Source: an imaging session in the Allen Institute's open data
# When the picture stays still, many inhibitory neurons in visual cortex grow more active

A sensory circuit facing an unchanging picture might be expected to fall quiet. The inhibitory neurons in this mouse's primary visual cortex mostly did the opposite. After a new pattern of stripes appeared they fired a brief burst and sank for a few seconds. Then more than half of them began to climb, roughly doubling their signal while nothing happened on the screen. The next change of pattern knocked them down, and the climb began again.

Such a ramp looks like anticipation of reward, but the mouse supplied its own control. After 22 minutes of good work it gave up the task and spent much of the remaining time sprinting. The ramp carried on. The sprinting also exposed a second surprise: while a pattern was still fresh, the superficial inhibitory cells were quiet both at rest and at top speed, and most active in between.

## The circuit and the experiment

Cortical inhibitory neurons fall into a few families. Parvalbumin (PV) cells inhibit the bodies of excitatory neurons, and somatostatin (SST) cells inhibit their dendrites. VIP cells, concentrated in the upper layers, mainly inhibit SST cells and are inhibited by them in return. Layer 1, just under the brain's surface, has its own inhibitory cells, which act on the tips of excitatory dendrites.

This four-month-old male mouse carried the calcium indicator jGCaMP8s in all of these families, so any assignment of a cell to one of them below is a guess. Two-photon imaging followed 484 cells for an hour, about 11 times a second, in eight planes 400 µm wide. Fifty cells lay in layer 1 (40 µm deep), 251 in an upper group (84–168 µm, from about the layer 1 border down) and 183 in a deeper group (220–292 µm). Activity is given as ΔF/F, the fractional rise of fluorescence above a cell's baseline.

The mouse was at the first stage of learning a change-detection task, head-fixed on a running disc. In this protocol a stationary, full-screen grating stays on with no blank intervals (Garrett et al., 2020). After an unpredictable 7 to 60 s it switched by 90°, among four versions labelled 0°, 90°, 180° and 270°. Licking within a second earned water, and licking early postponed the change. There were 301 changes, 21 of them with free water, plus 50 sham changes at which nothing happened.

For the first 22 minutes, called "working" here, the mouse caught all 70 test changes with a median delay of 0.31 s. It was impulsive, licking at 4 of 15 shams and aborting 79% of trials. For the last 38 minutes, "off task", it caught 12 of 210.

## 1. Most cells climb while the grating stays unchanged

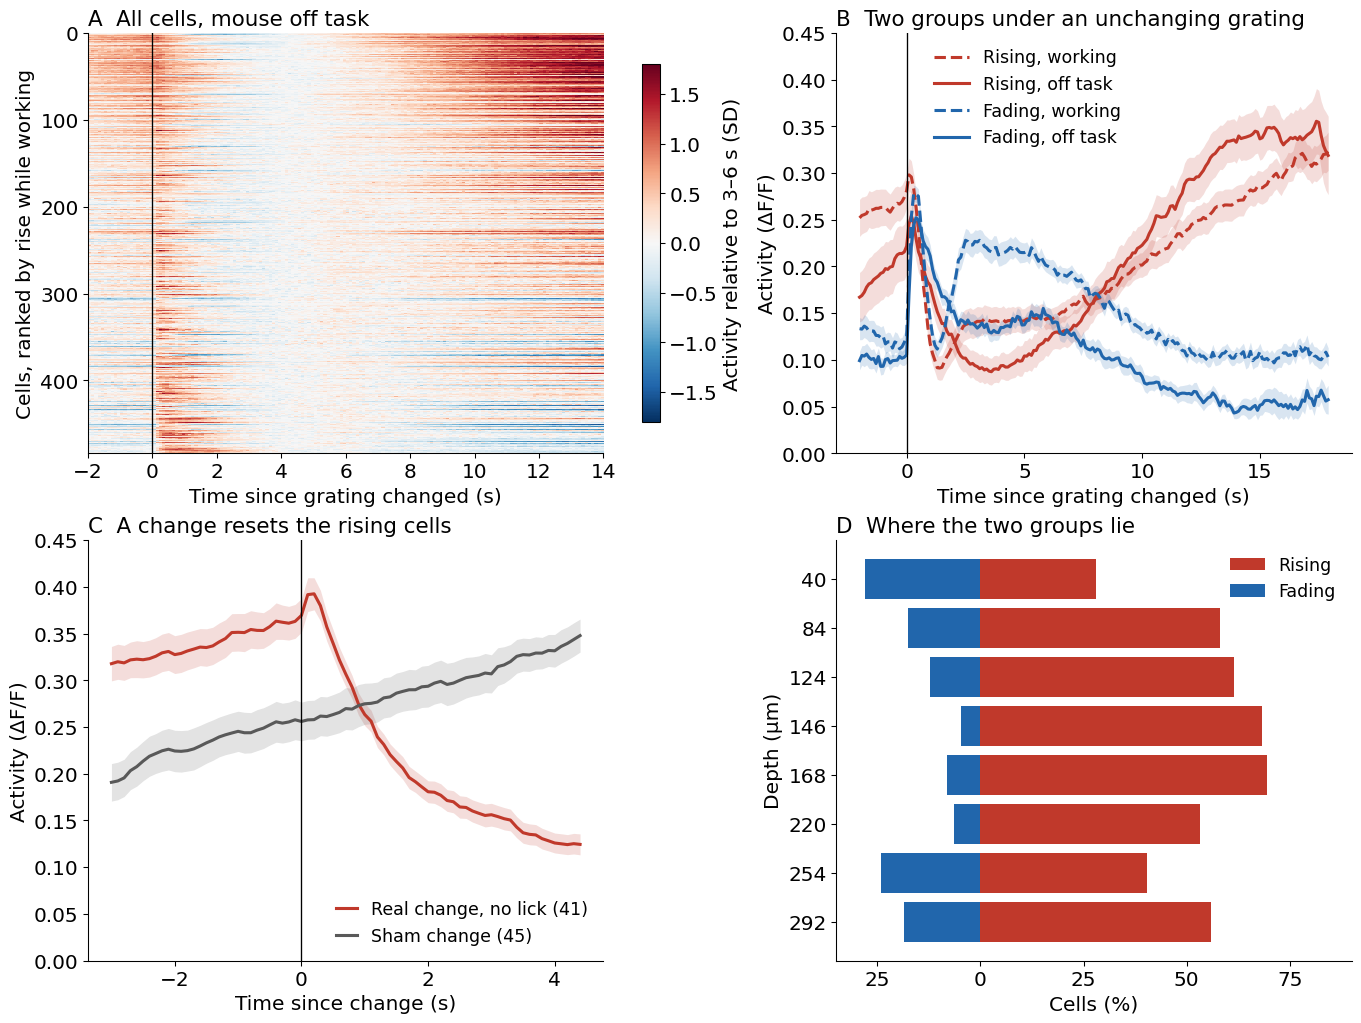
*Slow activity between changes. In A, cells are ranked by their rise during work and shown off task. In C, shams came earlier in the climb than real changes. Shading and error bars in all figures are standard errors across trials.*

Seventy-four gratings stayed on for at least 14 s. Between an early window (3–6 s) and a late one (11–14 s), 265 cells (55%) became reliably more active, going from 0.13 to 0.27 ΔF/F on average. Another 72 cells (15%) faded, from 0.18 to 0.09. Randomly shifted time points typically yielded no rising cells. The population as a whole gained about half again, from 0.14 to 0.21.

The rise appeared under all four gratings. On the 56 presentations with a clear S-shaped climb, it took about 6 s and reached its midpoint at a median of 10.6 s, with the middle half of cases between 8.2 and 12.5 s. A new grating undid it. After long presentations, changes that drew no lick dropped the rising cells from 0.36 to 0.14 within about 3 s, on 41 of 41 occasions. Shams after similarly long waits left them high.

The rising cells do not seem to be anticipating water. Of the cells that rose during work, 93% also rose off task, and the climb was full-sized (0.18) on 18 long presentations with no licks or rewards at all. Off task it was twice as large (0.20 against 0.11) and one to two seconds earlier. Premature licks did not grow more frequent as the cells climbed, and the cells' level just before a change did not predict reaction time.

Changes in running do not explain the rise either. It was nearly as large when speed stayed within 10 cm/s between the two windows (0.13, against 0.15 overall). It survived full subtraction of the surrounding tissue's glow, and fading cells in the same planes moved the opposite way. Arousal and eye movements remain possible contributors, since no eye measurements were available.

The likeliest mechanism is release from a suppression that wears off. Other work shows that high-contrast gratings drive SST cells and suppress VIP cells (Millman et al., 2020). During 10 s of a drifting grating, VIP and PV responses grow while most SST responses decline (Heintz et al., 2022). VIP cells also ramp up between familiar images later in this same task (Garrett et al., 2020). The present session shows a possibly related ramp at the first training stage, under a motionless stimulus, in an animal that had largely stopped seeking reward.

## 2. The climb reaches the surface last

Rising cells were commonest in the upper group, where they made up 64% of cells, compared with 50% of the deeper group and 28% of layer 1 (14 cells). They also joined in a repeatable order. Off task, the median rising cell reached half its climb at 7.9 s in the deeper group, 10.2 s in the upper group and 11.7 s in layer 1. The order of individual cells was similar in separate halves of those trials (rank correlation 0.75). During work the sequence was more compressed, at 9.4, 10.0 and 11.9 s.

A lag of two to four seconds across a quarter of a millimetre is far too slow for a signal passing along a chain of synapses. More plausibly, the cells share one slowly changing input and cross their thresholds at different times.

The fading cells are candidates for the source of the suppression. All but one of the 72 were excited by a change, on average about four times as strongly as the rising cells (0.13 against 0.03). Their decline roughly mirrored the others' climb. A natural guess is that they include adapting SST cells, and that the upper rising cells include the VIP cells those SST cells restrain.

Two results limit that guess. Once time, grating and speed were accounted for, the two groups barely opposed each other from moment to moment (correlation about −0.1). Fading was also less dependable than rising: only 61% of cells that faded during work did so off task. The rising group is probably too large to be one family.

## 3. Cells hold on to which grating is present

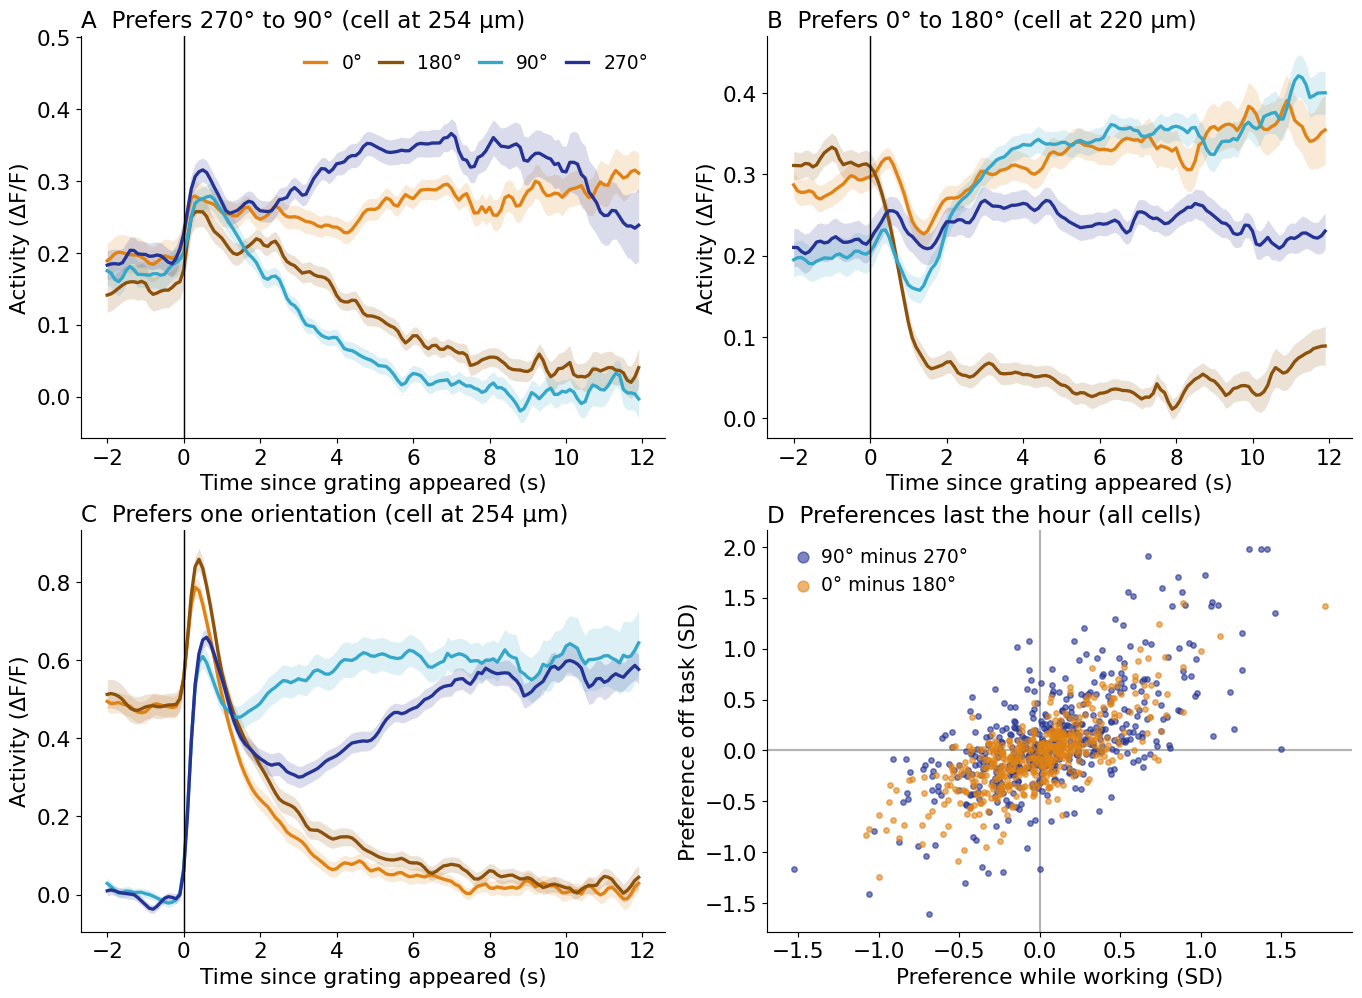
*Three strongly selective cells, and the stability of preferences across all cells. Gratings at 0° and 180° share one orientation, and those at 90° and 270° share the other. SD is each cell's standard deviation of activity.*

The slow rise could have meant that the image was fading from cortex, leaving the cells to behave as if the screen were blank. They did not. Three to seven seconds after a change, with running speed accounted for, 62% of cells distinguished the two orientations.

Unexpectedly, about as many distinguished gratings of the same orientation: 55% told 0° from 180°, and 64% told 90° from 270°. These differences were as large as those between orientations, about 0.08 and 0.11 ΔF/F against 0.09 (root mean square across cells). Some cells stayed active for many seconds under one grating and sank to baseline under its half-turned twin. Preferences measured during work matched those measured off task, with correlations of 0.65 to 0.75.

The population's pattern, learned from off-task trials, identified which of the four gratings was showing on 85% of working trials, where chance is 25%. It was still correct on 43 of 44 presentations at 11–14 s and on 23 of 26 at 17–20 s. Running cannot have supplied the answer, because the working mouse ran at the same speed under all four.

Depth shaped the balance of these signals. In the deeper group, the grating's identity accounted for 13% of the variance in activity and time since the change for 6%. In the upper group the shares were reversed, at 6% and 10%.

Turning a stationary grating by 180° can only shift where its light and dark bars fall. The cells are therefore probably reporting stripe position, although the exact images were not available to confirm this. Inhibitory neurons are often described as pooling their neighbours so broadly that such detail is lost. But the bars in this protocol are wide, about 12° of visual angle, so a cell pooling a small patch of the visual field could still lie mostly under a light bar or a dark one. Position in cortex explained little, though. Selective cells within 60 µm of each other shared a preference only 56–62% of the time, against 53% for distant pairs, which suggests that individual cells sample their inputs differently.

## 4. A change evokes a short burst below and a long one in layer 1

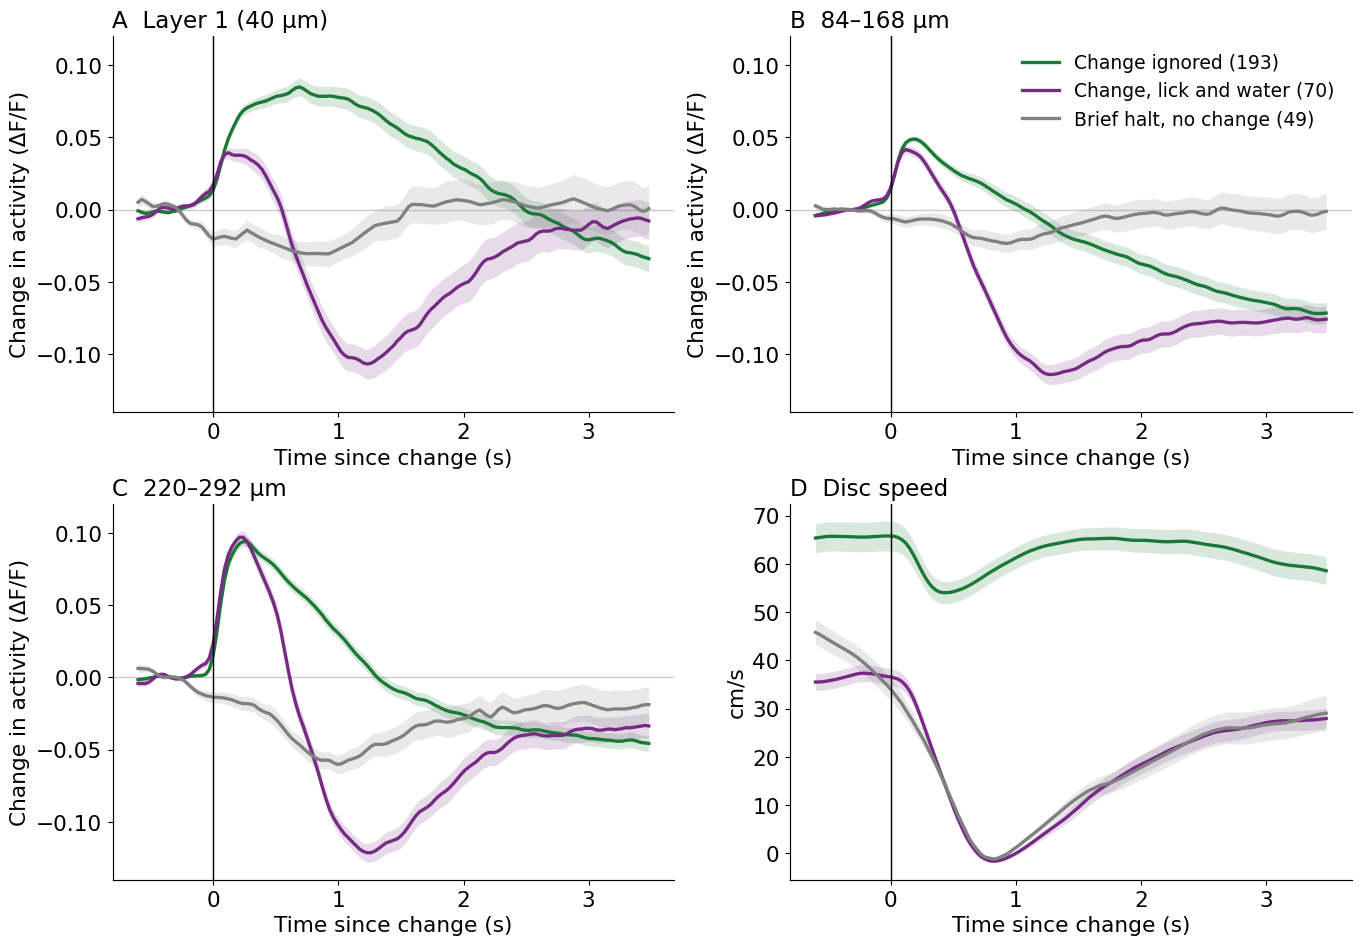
*Responses to a change, with and without a lick and reward. Grey traces show spontaneous halts, aligned so that their slowing matches that of rewarded trials.*

Within 0.35 s of a change, 80% of cells were excited (54% after fully subtracting the surrounding glow) and 5% were suppressed. No cell responded reliably to shams. The burst was twice as large in the deeper group as in the upper group (0.088 against 0.043). It did not wear down over the hour, staying between 0.05 and 0.07 in every ten-minute block. It was no smaller when the mouse ignored the change than when it licked (0.062 and 0.055), so the mouse did not quit because these cells had stopped registering changes.

The 193 ignored changes show the response free of licking and water. Below layer 1, the median responsive cell peaked at about 0.25 s and had fallen by half at 0.6–0.8 s. In layer 1 it peaked at 0.55 s and did not halve until 1.4 s. Nearly half of responsive layer 1 cells (19 of 40) peaked later than 0.6 s, compared with 17% of the cells beneath. The long response persisted when the mouse kept running fast, but its length varied. It halved at 2.1 s under the 0° and 180° gratings, which slowed the mouse, and at 1.0 s under the others, barely outlasting the deeper cells.

The quick burst probably reflects excitation arriving from the thalamus and layer 4, to which the deeper cells lie closest. Layer 1 receives feedback from other areas, and in auditory cortex some of its cells produce prolonged inhibition of excitatory dendrites (Abs et al., 2018). Slower feedback could explain their late peak, though slower calcium handling might also contribute. If the signal reflects firing, an ignored change is followed by a second or so of extra inhibition where feedback enters the cortex.

## 5. Stopping to drink quietens the population

On rewarded trials during work, the burst was cut short. The mouse stopped within about 0.6 s to drink, and by 0.9–1.6 s, 81% of cells had fallen reliably below their level before the change. The average fall was 0.11 ΔF/F and was similar at every depth. Only seven cells rose reliably above both their own baseline and their response to ignored changes.

Most of this trough needs no reward signal. Part is the reset of the climb, which had longer to build during work, when the typical wait was 16 s rather than 8 s. Ignored changes on average left the population at its starting level, but those ending a wait of over 11 s lowered it by 0.05. Another part is the stop: 49 spontaneous halts with a similar speed profile lowered activity by 0.03, and longer pauses lowered it much more. Allowing for prior activity, waiting time and standing still shrank the gap between rewarded and ignored changes to 0.03–0.05, which could reflect water or engagement. Unrewarded licking did not lower activity, and fourteen rewards collected off task, with less complete braking, gave only a small and uncertain dip.

The trough contrasts with the cortex-wide activation of VIP cells by reward during early learning of an auditory task (Szadai et al., 2022). Here the reset and the loss of movement-related drive may have buried any such signal.

## 6. Under a fresh grating, superficial cells are quiet at rest and again in a sprint

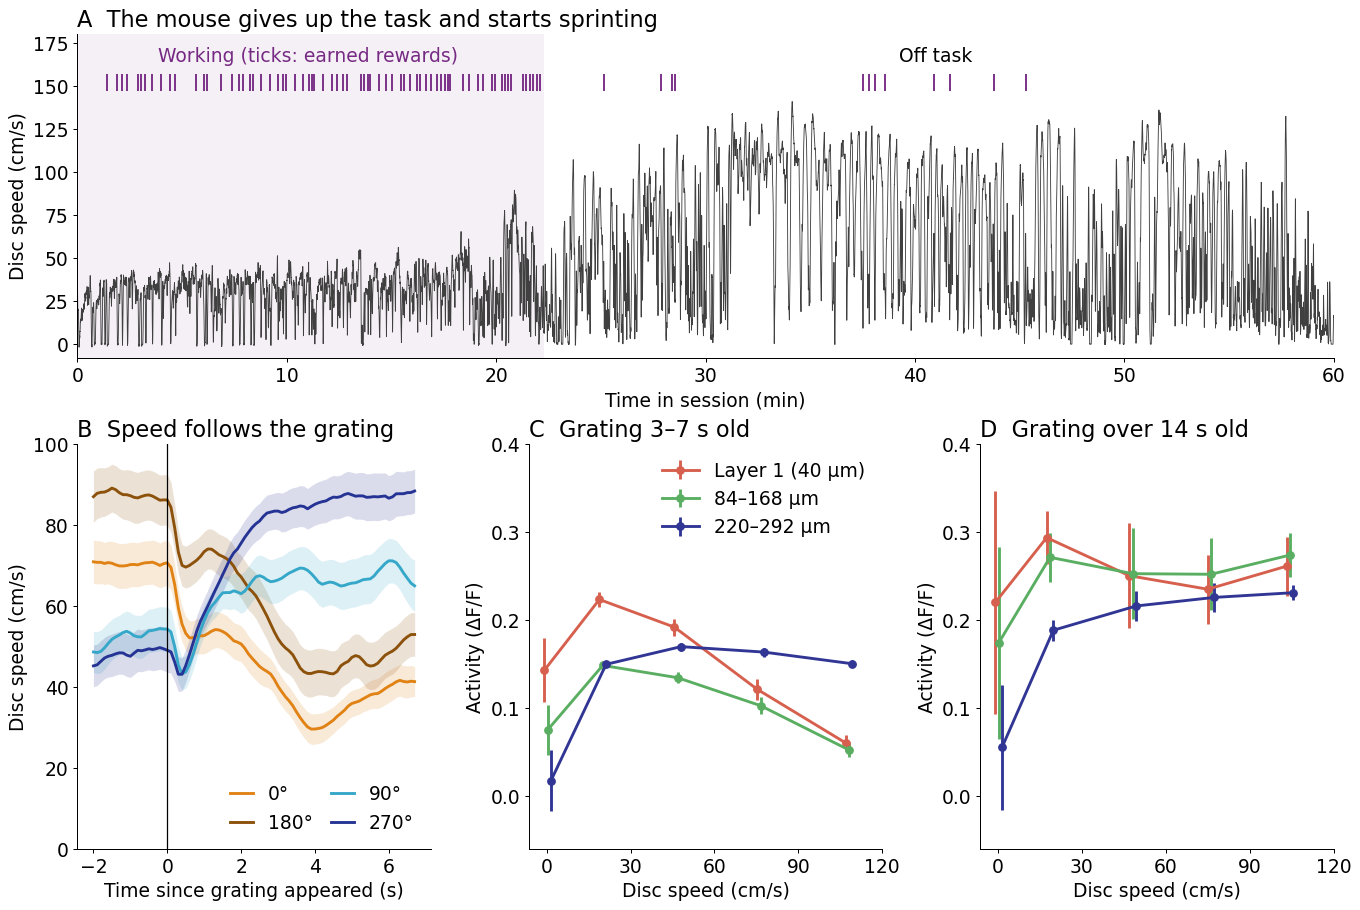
*Running across the hour, its dependence on the grating, and activity at different speeds. Panels B–D use off-task periods without licks. Resting points in D come from only three presentations.*

The mouse almost never rested. Its median disc speed was 33 cm/s during work and 60 cm/s off task, when the disc exceeded 90 cm/s for 30% of the time (stride speed itself was not measured). In the 12 off-task pauses lasting at least two seconds, 80% of cells were reliably less active than during nearby moderate running, and only two cells were more active. That agrees with the known recruitment of VIP, PV and SST cells by locomotion (Pakan et al., 2016).

Soon after a change, faster running did not bring more activity. From moderate speeds (8–35 cm/s) to sprints (above 90 cm/s), activity at 3–7 s fell from 0.22 to 0.06 in layer 1 and from 0.15 to 0.05 in the upper group. The deeper group stayed at 0.15. With grating and time in the session accounted for, 42 of the 50 layer 1 cells declined with speed and none increased. In the upper group 79% declined and 8% increased. The deeper group was split, with 40% declining and 28% increasing, although about 60% declined in the deepest plane. The superficial decline held under each grating separately, but was not evident over the narrow range of speeds during work.

The decline wore off as the grating aged. Beyond 14 s, in the ten presentations with sprints, layer 1 reached 0.26 against 0.29 at moderate speed, and the upper group was at 0.27 either way.

Dilating blood vessels can dim two-photon signals by amounts that vary with depth (Yogesh et al., 2025), and the tissue in every plane dimmed slightly in sprints. Hard running can also shift the brain. Neither is excluded, but an optical effect of speed alone should persist under an old grating.

Two opposing influences may be at work. Cholinergic input to visual cortex signals movement in a nearly all-or-none way (Yogesh and Keller, 2024), which could lift all the cells out of rest. Sprinting might then deepen the temporary suppression that a new grating sets off, perhaps through the deeper cells that increase with speed. That second step is a guess.

## 7. The circuit's input still steers a mouse that has quit

Off task, the grating went on controlling behaviour. When the mouse was running briskly, it braked after 92% of the changes it did not lick at, by a median of 21% within about half a second. Shams produced no braking.

It then settled at a speed that depended on the stripes: 77 cm/s under the 90° and 270° gratings, and 41 cm/s under the 0° and 180° gratings. The difference kept its sign in every quarter of the off-task period. During work the two speeds had been 29 and 31 cm/s.

The cause is unknown and need not pass through cortex, but it matters for the cells. Off task, the climb was three times as large under the sprint-provoking orientation (0.30 against 0.09), partly because it started lower; during work that orientation gave the smaller climb. A grating may thus change the cells' activity both directly through vision and indirectly through what it makes the animal do.

## What this session suggests

In this one mouse, inhibitory activity carried three overlapping signals. Deeper cells leaned towards reporting that the picture had changed and which picture remained, and upper cells towards how long it had stayed the same. Movement raised most of them, although under a fresh picture the superficial ones fell again at high speed.

If the upper rising cells are largely VIP cells, their climb would gradually free excitatory dendrites from inhibition as a scene grows stale. If many are PV cells, it would instead tighten inhibition. Excitatory cells were not recorded, so deciding between these outcomes needs their activity and the molecular identity of the rising cells.

